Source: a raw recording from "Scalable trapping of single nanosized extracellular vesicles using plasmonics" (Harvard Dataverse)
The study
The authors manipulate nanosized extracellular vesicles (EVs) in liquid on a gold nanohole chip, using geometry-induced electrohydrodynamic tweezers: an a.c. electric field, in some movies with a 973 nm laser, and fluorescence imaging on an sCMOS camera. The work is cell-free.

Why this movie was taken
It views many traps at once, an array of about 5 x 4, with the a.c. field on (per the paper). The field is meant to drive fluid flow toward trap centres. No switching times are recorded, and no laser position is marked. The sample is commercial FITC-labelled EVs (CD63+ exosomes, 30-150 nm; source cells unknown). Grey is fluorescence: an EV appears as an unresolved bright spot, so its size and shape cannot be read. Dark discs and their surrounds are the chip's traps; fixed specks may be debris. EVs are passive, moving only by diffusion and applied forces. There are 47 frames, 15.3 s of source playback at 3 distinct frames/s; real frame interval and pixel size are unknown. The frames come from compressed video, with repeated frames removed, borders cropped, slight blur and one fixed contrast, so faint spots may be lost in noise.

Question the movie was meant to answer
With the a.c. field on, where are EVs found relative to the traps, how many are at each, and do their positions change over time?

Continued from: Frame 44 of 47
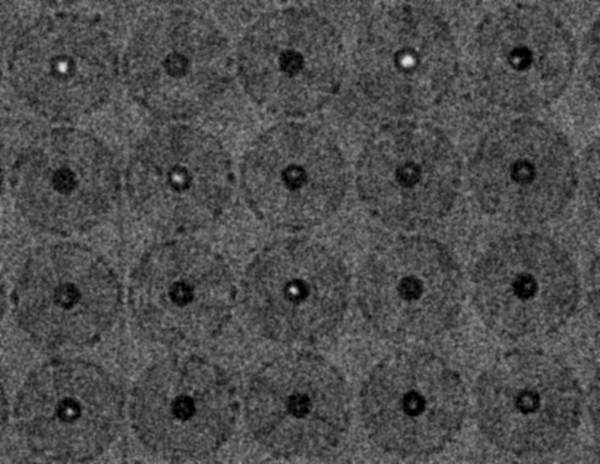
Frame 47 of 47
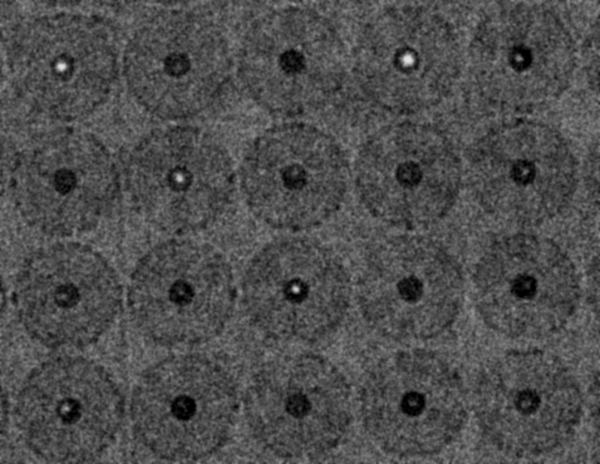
The four bright vesicles are still trapped when the movie ends, and none has visibly settled at one position. The third-row vesicle stays to the side of its dark disc, dips slightly, then returns to the middle. It has lost about half its light since the start, gradually, while the other three bright vesicles kept theirs. The second-row vesicle drops low and rises to the centre. The fourth top-row vesicle makes only a small upward excursion, and the first stretches vertically before becoming compact again. The dim first bottom-row vesicle drifts to the side of its disc.

Across the movie, four of twenty full traps hold bright vesicles. The first bottom-row and fifth top-row traps almost certainly hold dim ones, because their spots wander as far as the bright vesicles do, and about five more traps contain a still fainter moving signal. The second top-row trap's faint signal weakens and stops wandering visibly in the second half, so a dim vesicle there may have bleached or left. No bright vesicle is captured or lost, so loading must have preceded the recording.

Each bright vesicle typically stays within about a sixth of its disc's radius, and its position is almost forgotten from one frame to the next, as for fast thermal motion opposed by a restoring pull. Without a field-off period here, a slack tether cannot be excluded, nor can the spots show whether each is one vesicle or several.

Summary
Extracellular vesicles are passive membrane packets, so one this small stays put only if something holds it. In the authors' design, the a.c. field drives flow inward and vesicles stall at each trap centre; in a related platform a surface force is said to hold particles vertically [PMC13002945]. At playback time 0 s, four of the twenty full traps already held a bright vesicle: the first and fourth of the top row, the second of the next and the third of the one below. All four were still held at 15.3 s, with no bright vesicle captured or lost. At least two more traps, the first of the bottom row and the fifth of the top row, hold dim vesicles whose spots wander as far as the bright ones. The bright vesicles stayed mostly within about a sixth of their dark disc's radius, moved largely independently and repeatedly returned. The second-row vesicle spread into a diffuse patch at 9.3 s and was compact again at 9.7 s; most of its light never left the disc. The third-row vesicle lost about half its light gradually. The fourth top-row vesicle made the largest single step at 14.0 s and returned at 14.3 s. Independent thermal kicks against inward flow probably explain the wandering. A slack tether remains possible here, but in a companion recording (Supplementary Movie 4) seven vesicles outside the laser spot left their trap centres within about five frames of the field going off, which makes tethering unlikely in general.

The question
The movie answers partly. Vesicles are found at trap centres: four traps show one bright spot each, two more show a dim moving spot, and about five others a still fainter moving signal. Three are undecided and six look empty, and no clear vesicle appears between traps. The spots cannot show whether each is one vesicle or several. Positions change only within traps, in the inner third of the dark disc apart from the second-row vesicle at frame 29. They are nearly unrelated from one frame to the next, so each vesicle explores its trap in about one frame interval or less. Bright occupancy stays the same; one faint signal, in the second top-row trap, weakens and may mark a dim vesicle bleaching or leaving. Gathering is not shown, because the vesicles were there from the start. With no field-off period, this movie alone cannot show that the field gathered or holds them.

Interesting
The third-row vesicle halves in brightness while its neighbours do not, and its spot does not widen as defocus would require. FITC bleaching specific to that vesicle, or stepwise loss from a cluster too fine to resolve, could explain it; confidence that the fading is real is high, in the cause low. Bleaching-step counts under varied illumination, with electron microscopy of the same site, would separate these.

The bright and dim spots wander alike, so the dim ones probably are smaller or more weakly labelled vesicles in the same kind of trap, and counting only bright spots underestimates loading. Confidence is high for the first bottom-row and fifth top-row traps and moderate for the fainter ones. Imaging the same traps before loading, then with a second membrane dye and after switching the field off, would test this.

The fourth top-row vesicle is the brightest and moves slightly less than the others on average, yet makes the largest single step. It could be larger, a cluster, or simply more heavily labelled. Confidence is low, from one vesicle whose core is clipped by the display. Measuring displacement against unclipped brightness across many traps would test it.

The second-row vesicle streaks and spreads reversibly with little loss of total light. This probably reflects movement during exposure or changes in height, with moderate confidence; two unresolved vesicles are less likely. Shorter exposures and imaging at two focal planes would decide.

